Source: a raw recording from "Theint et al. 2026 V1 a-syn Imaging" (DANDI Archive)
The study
Thy1-jRGECO1a mice were injected in primary visual cortex (V1) with either alpha-synuclein pre-formed fibrils, which seed aggregates like those of Lewy body dementias, or a control solution. They were then imaged awake through a cranial window over the following months, to ask how cortical alpha-synuclein pathology affects spontaneous and visually evoked activity.

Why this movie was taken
It is one of many recordings, not chosen for what it shows. Mouse 307, awake and head-fixed, upper layers of V1, 3 months after injection; the file does not say fibrils or control. Two-photon imaging of the red calcium indicator jRGECO1a, brighter when neurons and their processes fire; it does not report aggregates. Left: fluorescence. Right: same field, rise above each pixel's 30th percentile, 0% black to +75% white; faint flickering grain is photon noise. By protocol, gratings drifting in one of 8 directions were shown to the opposite eye for 1 s, with 3 s gray between; onsets and directions are not in the file. 150 frames, 0 to 59.6 s, each averaging 4 raw frames (10 Hz), so 0.4 s apart; pixels 1.1 µm. Frames are rigidly aligned and smoothed; motion in depth and bleaching are uncorrected.

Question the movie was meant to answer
Which neurons or processes, if any, change in fluorescence while gratings are presented, when, and how are these changes distributed across the field?

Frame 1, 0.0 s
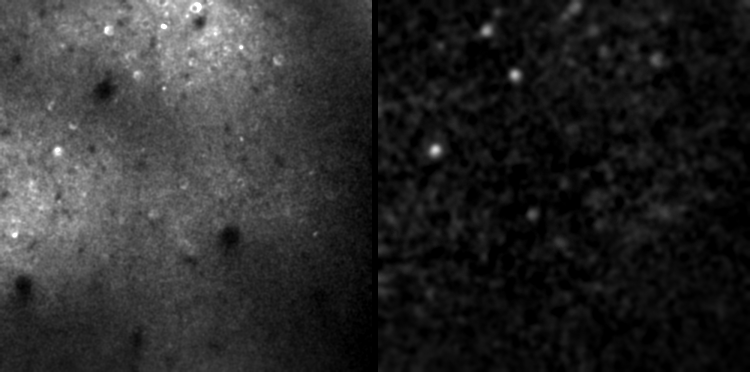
The upper-layer circuit of this awake mouse's V1 is sparsely active as the recording opens. Three compact, cell-body-sized spots stand clearly above their own baselines, a few others rise faintly, and most of the field sits near rest.

Thy1 drives jRGECO1a mainly in excitatory pyramidal neurons. Spikes open voltage-gated calcium channels, and the indicator brightens as it binds the calcium, then fades quickly: in anaesthetised Thy1-jRGECO1a mice the V1 signal halves within about 0.11–0.18 s of its last peak (PMC6181368). Many somata appear as thin rings because the indicator fills the cytoplasm and is largely kept out of the nucleus. The hazy glow between them is neuropil, the mesh of dendrites and axons. The round dark gaps are probably penetrating vessels, and the broad dim zones may be shaded by surface vessels or hold less indicator, so silence there is weaker evidence. A steadily bright, filled soma need not be firing, so the rise above baseline is the better guide.

Gratings should reach V1 through the retina and thalamus, recruiting neurons tuned to each direction, while running and arousal also modulate firing. Alpha-synuclein aggregates, if present, could disturb that balance, but this mouse's treatment is unknown. With no stimulus times, these first active cells could be visually driven, spontaneous, or decaying from earlier spikes.

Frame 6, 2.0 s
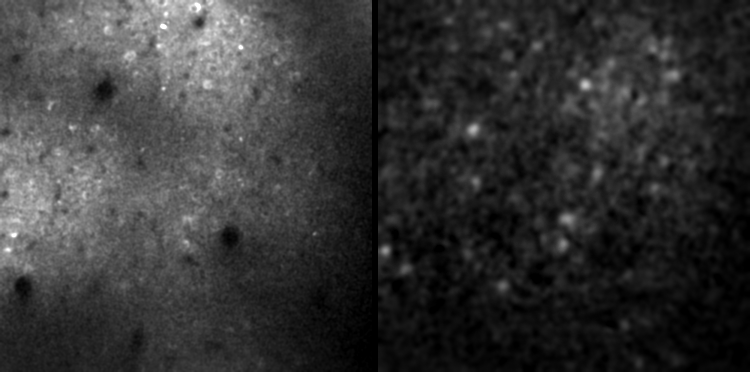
A second, larger group of neurons fires in a staggered sequence, so activity passes between cells rather than staying with the opening three. Those three fade by 0.4 s as their calcium is cleared; the whole field also dims by about 9% then, from quieter neuropil or an imaging change. By 0.8 s two other somata light up sharply. One stays near the top of the scale through 1.6 s and falls at 2.0 s, which implies about a second of continued spiking with so fast an indicator; the other is already fading at 1.2 s. One of the opening cells rises again at 1.2 s, and a pair near a probable vessel brightens through 1.6 s.

The neuropil also rises modestly from 1.2 s, and at 2.0 s is most evident around the fading burst cell, probably reflecting pooled axonal and dendritic input, with recovery from the dip contributing. A grating could recruit neurons this way, but so could spontaneous or arousal-linked activity; one episode cannot separate them.

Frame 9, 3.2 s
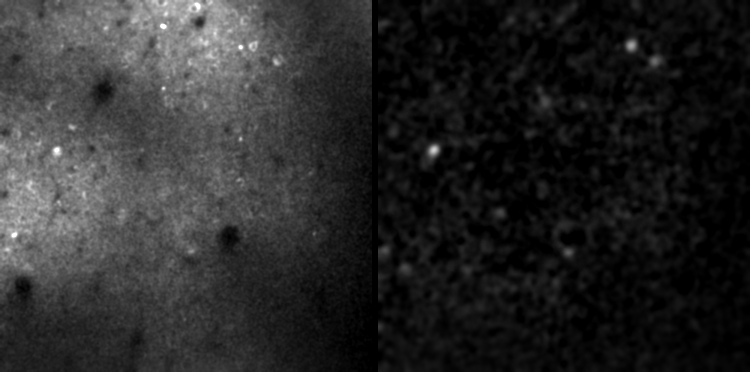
The broad rise in activity subsides, and the circuit returns to sparse firing carried by a few cells. Neuropil fluorescence falls through 3.2 s and most of the somata active at 2.0 s fade by 2.4 s, consistent with pooled input waning and calcium being cleared.

Against that falling background, individual neurons still switch on: one soma brightens at 2.8 s while another to its side begins to rise. By 3.2 s that second cell stays active, a close neighbour joins it, and one of the three neurons active at 0.0 s jumps again from near rest to the strongest signal in the field. Such abrupt, local onsets probably reflect short spike bursts. The first soma is essentially gone by 3.2 s, as expected after a burst, because signals from this indicator can halve in under 0.2 s in such mice (PMC6181368).

This scattered firing could be spontaneous, or a few tuned cells answering a grating; the neuropil shows no accompanying field-wide response.

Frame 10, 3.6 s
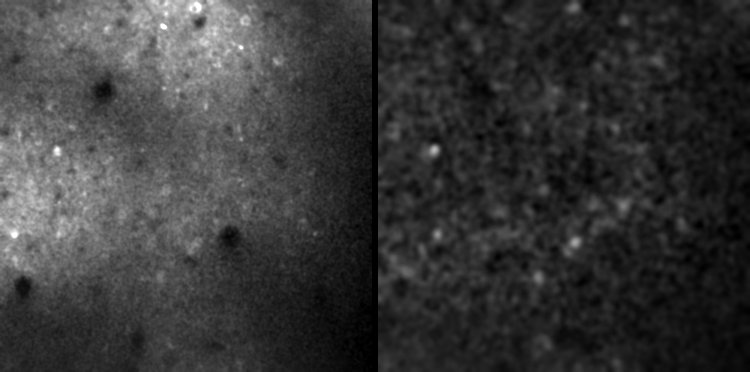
The active set turns over again while the neuropil rises across the whole field, so this may be the start of a second shared rise in input. Mean fluorescence climbs about 9% within 0.4 s, to at least the level reached at 1.2–2.0 s, but few somata join it, and one frame cannot show whether cells will follow.

The recurring soma that had just jumped stays elevated, only slightly weaker, which implies a few further spikes, since this indicator would otherwise lose most of its signal in 0.4 s. A soma beside one of the probable vessels brightens next to a spot that was already faintly active, and a few scattered somata rise weakly.

The neighbouring pair drops almost to the surrounding level within 0.4 s, also in the fluorescence itself. The indicator's fast decay allows that once spiking stops, so no shift in depth is needed, although one could still contribute to the diffuse lift.

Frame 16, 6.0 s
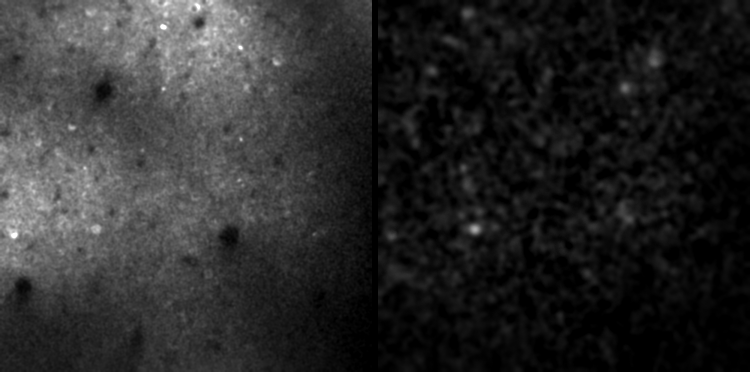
The circuit now recruits its largest group of neurons so far: at 4.8 s more than a dozen somata brighten nearly together, with local neuropil, then fall quiet within about a second. The lift at 3.6 s was a separate rise. It persisted at 4.0 s, when a few somata, including one of the opening three, fired strongly, and it had subsided by 4.4 s.

Membership shifts during the event. A tight cluster near the vessel leads at 4.8 s; by 5.2 s one of its cells has faded while others appear farther away, probably reflecting different spike timing. Most are dimming by 5.6 s, and by 6.0 s only one new soma stands out clearly. Discrete cells changing at different times argue against a change of focus as the cause.

Responding cells concentrate in half the field; the dim, possibly shaded zone stays mostly silent, which is weaker evidence. The brief duration and roughly 4 s gap since the first episode fit a grating response, but two episodes cannot exclude spontaneous or arousal-driven bursts.

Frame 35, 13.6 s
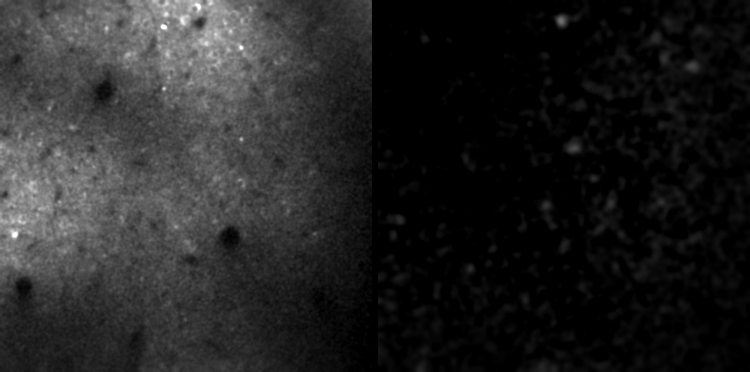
Activity passes among small, partly overlapping sets of neurons, with shared rises near 6.8, 9.2 and 10.8 s, and the interval ends in quiet. At 6.8 s one edge soma flares among about a dozen active cells; by 7.2 s clusters elsewhere, some beside a probable vessel, are raised with a widespread neuropil lift. The whole field then dims by 6–10% through 8.8 s, yet at 8.4 s one soma fires strongly with a few weaker neighbours, so those cells' calcium rises are not a field-wide brightness change. Three intense somata break the lull at 9.2 s, and about fifteen cells are raised at 10.8 s.

Some cells recur. The soma that fired longest in the first episode is bright again at 9.2 s, near rest at 11.2 s and strong at 12.4 s, probably separate bursts. Two of the opening three fire together at 7.6 s.

The faint background favours one side of the field at 12.4 s and the opposite side at 13.6 s, which could be tilt or regional input.

Rises near 0.8–1.2, 4.8 and 9.2 s are roughly 4 s apart, and those at 6.8 and 10.8 s repeat the same spacing. Gratings could produce this if different neurons respond at different points of each cycle, but so few cycles cannot exclude chance.

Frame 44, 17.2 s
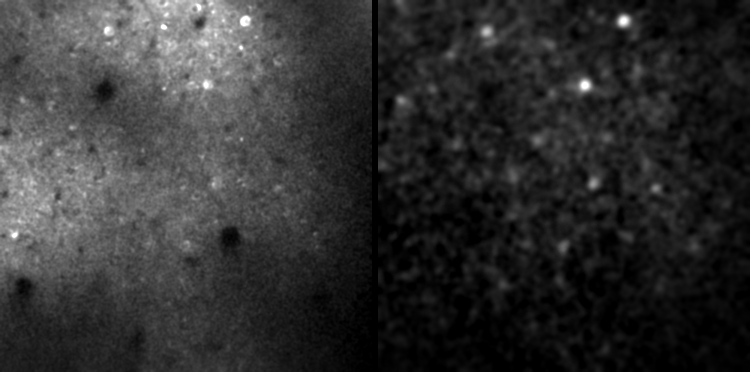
The circuit breaks its quiet with two rounds of firing, carried by largely different neurons. About ten scattered somata are raised at 14.0 s with a modest neuropil lift, and a few are strong at 14.4 s. All but one of the strongest have faded by 14.8 s, when others rise, and the field is again near rest at 15.2 s.

The second round builds cell by cell around a lull. Two somata are bright at 16.0 s, one of them active at 0.0 s. At 16.4 s the whole field dims by about a tenth and both fall to rest. That same opening cell returns at 16.8 s and strengthens by 17.2 s, while another starts at 16.8 s and becomes one of the two strongest. Nearby, a weak elongated signal probably spans two neighbouring somata: one was active at 14.4 s, and the other flares strongly at 17.2 s.

Neuropil rises within 0.4 s at 17.2 s, mainly in the half of the field holding the brightest cells, consistent with shared input. This moment fits a 4 s rhythm from 1.2 s, and the 16.4 s dip comes 8 s after the one at 8.4 s. The 14.0 s round falls between those beats, so visual drive remains unproven.

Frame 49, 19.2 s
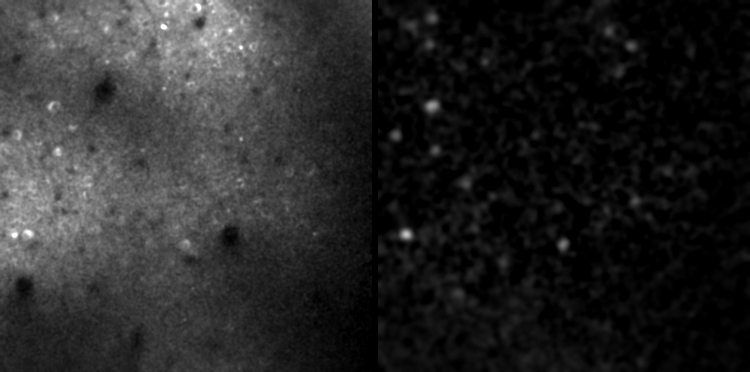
The shared input seen at 17.2 s is brief: neuropil stays raised at 17.6 s, falls from 18.0 s and is near rest by 19.2 s, while firing passes to other neurons. The three strongest somata at 17.2 s lose most of their signal within 0.4 s, which this fast indicator allows once a burst ends. Several others brighten sharply at 17.6 s, and one of them stays strong at 18.0 s before fading, so these cells fired bursts of their own.

A soma near a probable vessel peaks at 17.6 s but remains raised through 19.2 s, suggesting repeated spiking. Across the field, another fires from 18.4 s and peaks at 18.8 s, beside a steadily bright soma that shows little rise. A few nearby cells join at 19.2 s, without neuropil support.

A grating could explain the opening second. The later, scattered onsets look more spontaneous, though delayed responses, or responses to a grating's end, remain possible.

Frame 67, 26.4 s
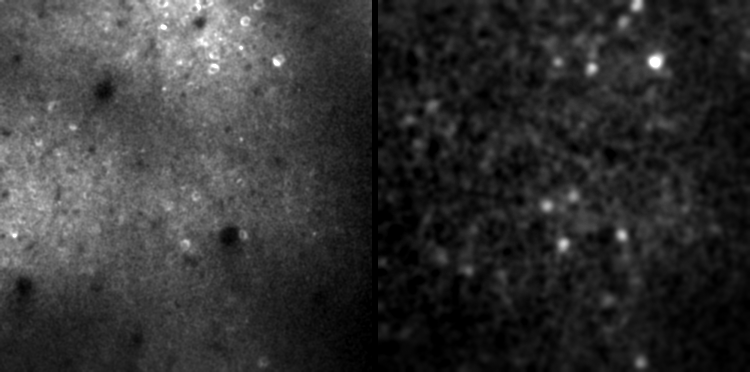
After several smaller rounds, the circuit recruits a larger group: at 26.0–26.4 s about a dozen somata are raised together with a field-wide neuropil lift, consistent with shared input or arousal. Discrete somata, many in the half with most earlier responders, stand far above that lift, so a focal or brightness change cannot explain it all.

Before this, firing passed between cells. A neuron active at 0.0 and 3.2 s, weak at 19.2 s, is intense at 19.6–20.0 s and gone by 20.8 s, when over a dozen weaker somata are raised. Another flares at 21.6 s with modest local neuropil. An edge soma is intense at 22.8 s, drops, and flares again at 24.0 s while nearly everything else rests and the field is about 7% dimmer.

Some neurons repeat. One near a probable vessel is raised at 19.2, 22.8 and 26.4 s but not at 25.2 s, and the strongest cell at 26.4 s was weakly active at 21.6 s. The deep field-wide dips so far, at 0.4, 8.4–8.8, 16.4 and 24.0 s, are about 8 s apart, a multiple of the 4 s grating cycle. This hints at drive by the stimulus, but neither its onsets nor the cause of the dips is recorded.

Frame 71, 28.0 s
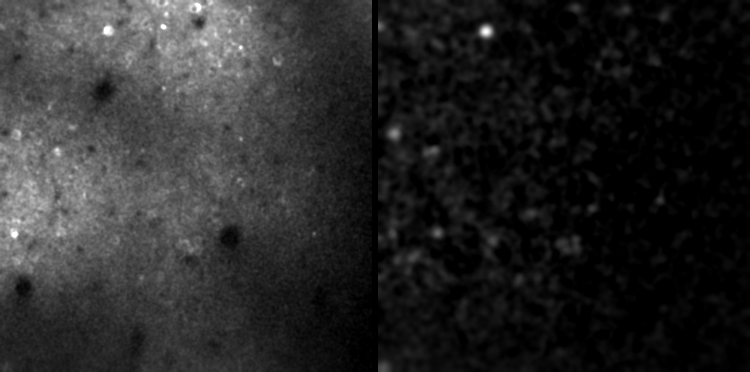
The shared event recruits further neurons for about 0.4 s, then collapses within a second while a separate cell keeps firing. At 26.8 s the strongest soma is already fading, but the one near a probable vessel brightens further and several between the two groups switch on, with neuropil still raised. Such staggered timing suggests the neurons spike at different moments within a common period of input or arousal. One late member peaks at 27.2 s as neuropil falls, and most are gone by 27.6 s.

Across the field, one of the neurons active at 0.0 s is raised from 26.8 s and climbs steadily to its strongest at 28.0 s. Neuropil briefly lifts again at 27.6 s, mostly on that side, and then falls, so the cell's continued rise points to continued or repeated spiking. A soma near the edge joins weakly at 28.0 s.

The half that held most responders is now the darkest, which could be waning local input or tilt. Opening neurons have fired before, near 4.0, 7.6, 16.0 and 19.6 s, at multiples of about 4 s. A response late in each grating cycle would look like this, although nothing here records the stimulus.

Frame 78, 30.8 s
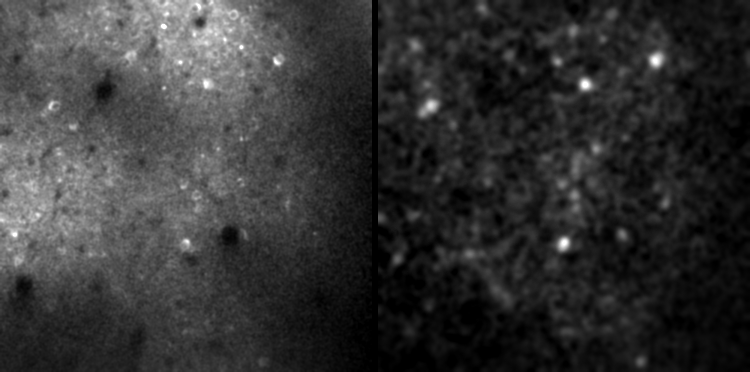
The circuit drops into its deepest apparent quiet, then starts a new shared event with different leading cells. By 28.4 s the soma that was strongest at 28.0 s has vanished and the whole field, neuropil included, is 11–13% dimmer than usual through 28.8 s. Vessels, nuclei and puncta keep their outlines, so no change of plane is evident; quieter neuropil is possible, as is a brief imaging change. Earlier dips at 8.4, 16.4 and 24.0 s put this one near the same 4 s beat.

A brief lift at 29.2 s with one or two bright somata fades by 29.6 s. By 30.0 s a few somata, including one near a probable vessel, rise weakly. At 30.4 s two widely separated somata flare sharply. At 30.8 s one remains strong while the other dims beside a faint neighbour; the vessel-side cell strengthens over 0.8 s and another switches on. This staggering points to separate spike bursts, while neuropil and several weak central cells rise together, suggesting shared input.

The event follows the 26.4–26.8 s one by 4 s, and the 29.2 s lift comes 12 s after the 17.2 s rise. Both intervals suit gratings, though stimulus times are missing.

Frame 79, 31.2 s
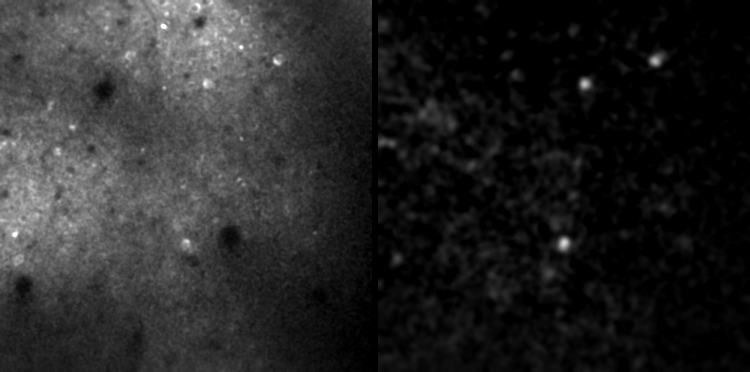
The shared event breaks off within 0.4 s, leaving three neurons clearly active: the soma near a probable vessel and the two strong cells in the half that held most earlier responders. All three dim but stay well above baseline, so they probably fired a few further spikes, because this indicator would otherwise lose most of its signal in that time. They persist although the background around the latter two has fallen to or below baseline, so their rise is not a brightness artifact.

The weak central somata and the neuropil around them nearly disappear, and the soma that was already dimming across the field loses its compact signal, also in the fluorescence itself. The indicator is fast enough to follow such an abrupt end of firing, so shared input at 30.8 s remains a good reading. Faint background survives mainly on the opposite side, which could mean tilt or uneven neuropil activity.

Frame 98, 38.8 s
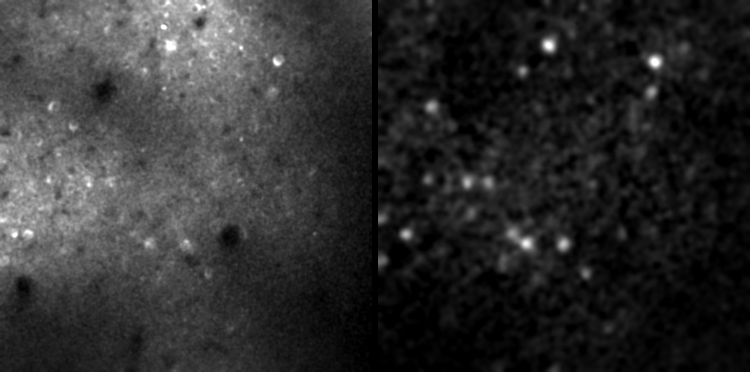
The circuit passes through two deep lulls, each followed by new recruitment, and at 38.8 s raises one of its broadest groups: about sixteen somata over only a modest neuropil lift. That contrast between cells and background favours real spiking, and suggests shared visual, arousal-related or recurrent input.

At 31.6–32.4 s the field is about 8% dimmer, and at 36.4 s about 12%. In the first lull an opening neuron stands out at 31.6–32.0 s, while a strong soma from 31.2 s falls silent, restarts at 32.4 s and is intense at 32.8 s beside another. The vessel-side cell and one across that vessel are active at 33.6 s, about fifteen weaker somata at 34.8 s, and mainly diffuse neuropil at 35.2 s.

The vessel-side cell leads the recovery by 37.2 s. At 37.6 s an edge soma flares and stays intense through 38.4 s; another, also active at 31.2 s, stays strong to 38.8 s, implying continued or repeated spiking.

Lulls at 28.4, 32.4 and 36.4 s and group rises at 26.8, 30.8, 34.8 and 38.8 s now keep 4 s spacing over several cycles, which favours drive by the grating schedule, though its onsets remain unknown.

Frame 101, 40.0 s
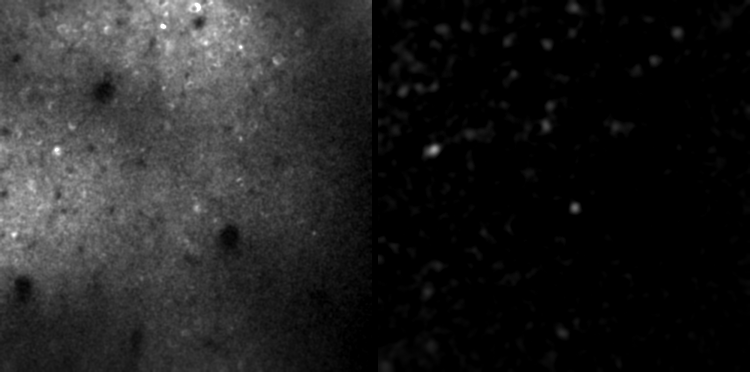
The broad recruitment ends within about a second, and firing passes to a few other neurons. By 39.2 s most of the active somata have dimmed along with the neuropil, including those near the probable vessel, which are essentially gone by 39.6 s. That is consistent with a brief shared input followed by calcium clearance. One of the two brightest cells from 38.8 s fades quickly, but the other holds through 39.6 s, suggesting further spikes, before nearly vanishing at 40.0 s.

Others start as the group falls silent. At 39.6 s all three neurons that opened the recording are raised again together. Two are almost gone 0.4 s later, while the third holds at 40.0 s against a falling background, which points to continued spiking. A soma near the vessel that was barely raised before also appears weakly at 40.0 s.

The background at 40.0 s survives faintly toward one corner only, which could be tilt or waning input. The trio's return comes almost ten 4 s cycles after 0.0 s, as a late response to a repeated stimulus might, but chance reactivation remains possible.

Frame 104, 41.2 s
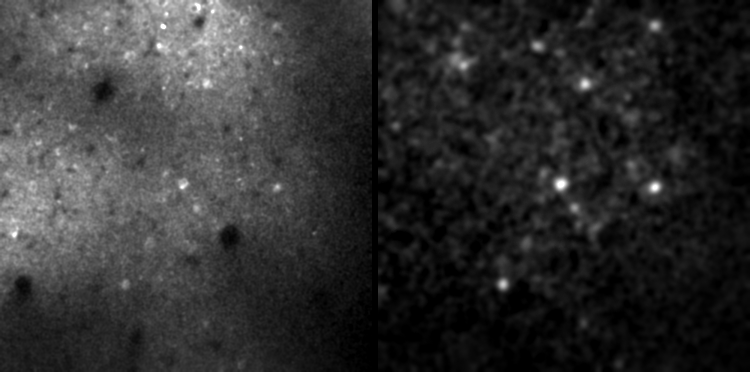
The circuit falls almost silent and then assembles a new shared event within about 0.8 s, led by different neurons. At 40.4 s the field is about 8% dimmer, nearly all of it at or below baseline, and both somata visible at 40.0 s have vanished, which the indicator can follow if spiking simply stops. The one near the vessel reappears weakly by 40.8 s; the other does not.

A soma away from the vessel fires first, rising sharply at 40.8 s with a faint neighbour and holding through 41.2 s. A central cell, weak at 40.8 s, then becomes the brightest, while one across from it and another in the dimmer zone jump from near rest, probably in short bursts. Neuropil lifts broadly alongside, suggesting shared input; the compact, staggered somata exceed that lift.

The 40.4 s lull continues the series at 28.4, 32.4 and 36.4 s, and recruitment again follows within a second. Repetition at the 4 s grating interval favours an effect of the stimulus cycle, although whether grating onset, grating end or a linked movement sets it cannot be told.

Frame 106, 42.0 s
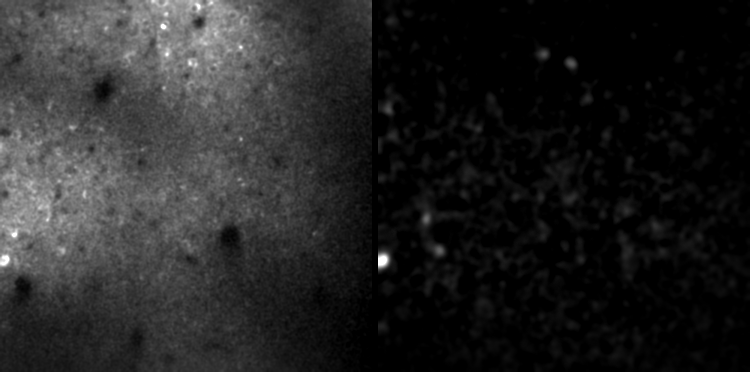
The shared event at 41.2 s collapses within about 0.8 s, and firing passes to other neurons. At 41.6 s the central soma is still clearly raised but weaker, while most other members have dimmed sharply. In the half with most earlier responders, one soma dims as its immediate neighbour and another nearby cell brighten, so recruitment continues as the group fades. By 42.0 s the central soma has vanished, even in the fluorescence, and background there is at or below baseline; successive falls of this size fit clearance and indicator unbinding after spiking stops.

A soma at the field edge near a probable vessel then flares from barely raised to strongest in 0.4 s. It shows a bright ring of cytoplasm in the fluorescence, and the steadily bright soma beside it shows no such rise, favouring a real burst. Two weaker spots joined by a faint curved signal lie nearby, perhaps somata with a process. Such brevity fits a grating response, but the edge cell's late, isolated onset may be spontaneous.

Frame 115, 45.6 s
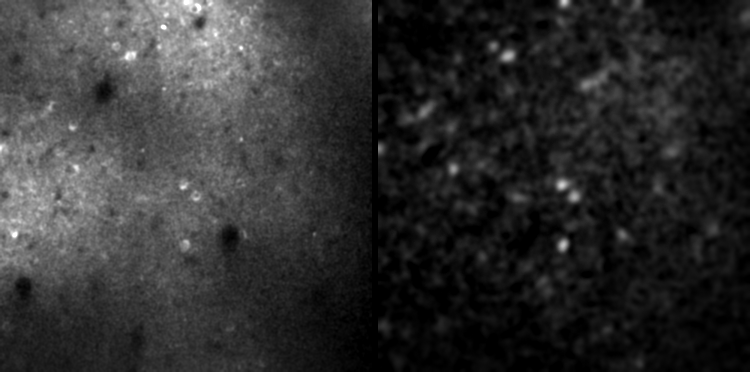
The circuit falls nearly silent, then assembles another shared event in stages. The edge soma has lost more than half its signal by 42.4 s, as expected after a real burst. Nearby firing passes on: one of two active somata strengthens at 42.4 s as its neighbour vanishes. A diffuse neuropil lift at 43.6 s, mainly in the dimmer zone, recruits few cells, and by 44.0–44.4 s the field is 8–10% darker than usual.

One soma emerges at 44.4 s while the background is still dark, followed by several at 44.8 s as neuropil rises in part of the field. A cell beside a probable vessel peaks at 45.2 s and remains raised at 45.6 s, suggesting continued spiking. By then neuropil is raised over much of the field, a central pair switches on, and elsewhere an active soma dims as its neighbour brightens. Staggered somata exceed the diffuse lift, favouring shared input.

The lull is the fifth in a row at 4 s spacing, after 28.4, 32.4, 36.4 and 40.4 s, and the event follows that of 41.2 s by about 4 s. The grating cycle therefore probably paces both, directly or through arousal and movement linked to it.

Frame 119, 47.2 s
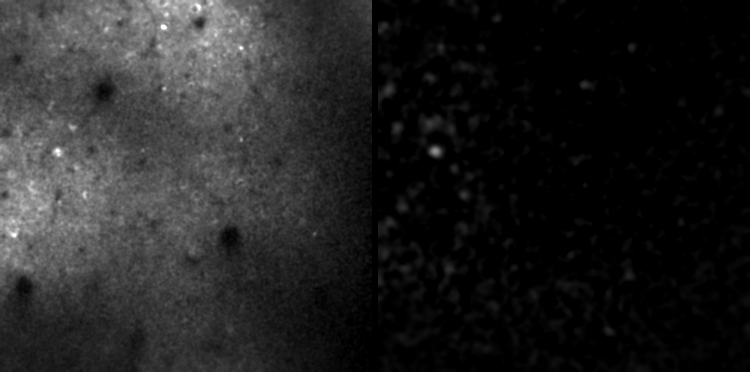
The shared event winds down as firing passes from cell to cell, until the circuit falls almost silent by 47.2 s. At 46.0 s the vessel-side soma and most strong members dim, but one of the central pair brightens as its neighbour weakens, so even adjacent neurons probably spike at different moments. The edge soma that flared at 42.0 s switches on again then and holds through 46.4 s.

As the central pair fades at 46.4 s, a weak elongated signal present since 45.6 s sharpens into two touching spots, probably neighbouring somata or a soma with a process. One flares, then dims over 0.4 s to match the other, consistent with a short burst.

Both nearly vanish by 47.2 s as most background drops below baseline. One soma stands out abruptly where background survives: it is an opening neuron, last clearly active at 39.6–40.0 s, so it returns about two 4 s cycles later and probably fired a real burst. The staggered recruitment over more than a second fits decaying shared input, visual or arousal-related, followed by locally timed firing.

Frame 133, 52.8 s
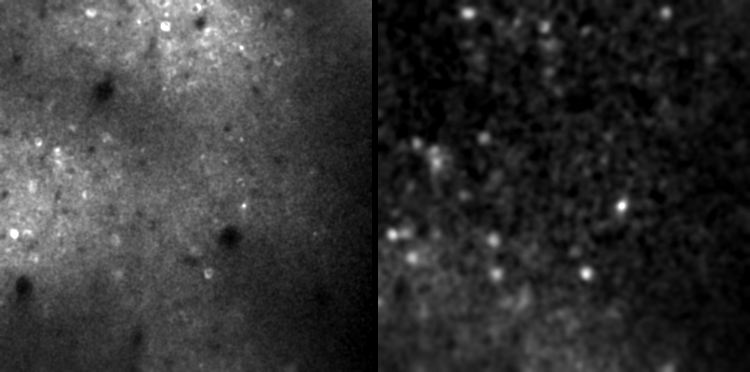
The circuit recovers from near silence through small, changing groups of neurons, then recruits about twenty somata at 52.8 s, in several parts of the field. A soma flares at 48.4 s over a modest neuropil lift. Another is intense from 48.8 to 49.6 s, implying sustained spiking, and has weakened by 50.0 s, when a central cell is bright instead. In a touching pair at the field edge, one neuron is strong at 49.2 s, weaker at 50.0 s, then intense from 50.4 to 52.0 s, implying repeated spiking while its neighbour stays steadier.

The lone soma from 47.2 s flares again at 51.6–52.0 s with little background, supporting real bursts there. At 52.8 s it has dimmed, while two somata flanking a probable vessel stand out; one was weakly active at 49.2 and 50.8 s. Neuropil rises mostly in the dim zone, so tilt may contribute, but the compact somata exceed it, favouring shared input.

The 49.2 and 52.8 s rises loosely continue 4 s spacing from 45.6 s, though the dip at 47.6 s is shallow and none stands out near 52.4 s, so the field-wide lulls do not mark every cycle.

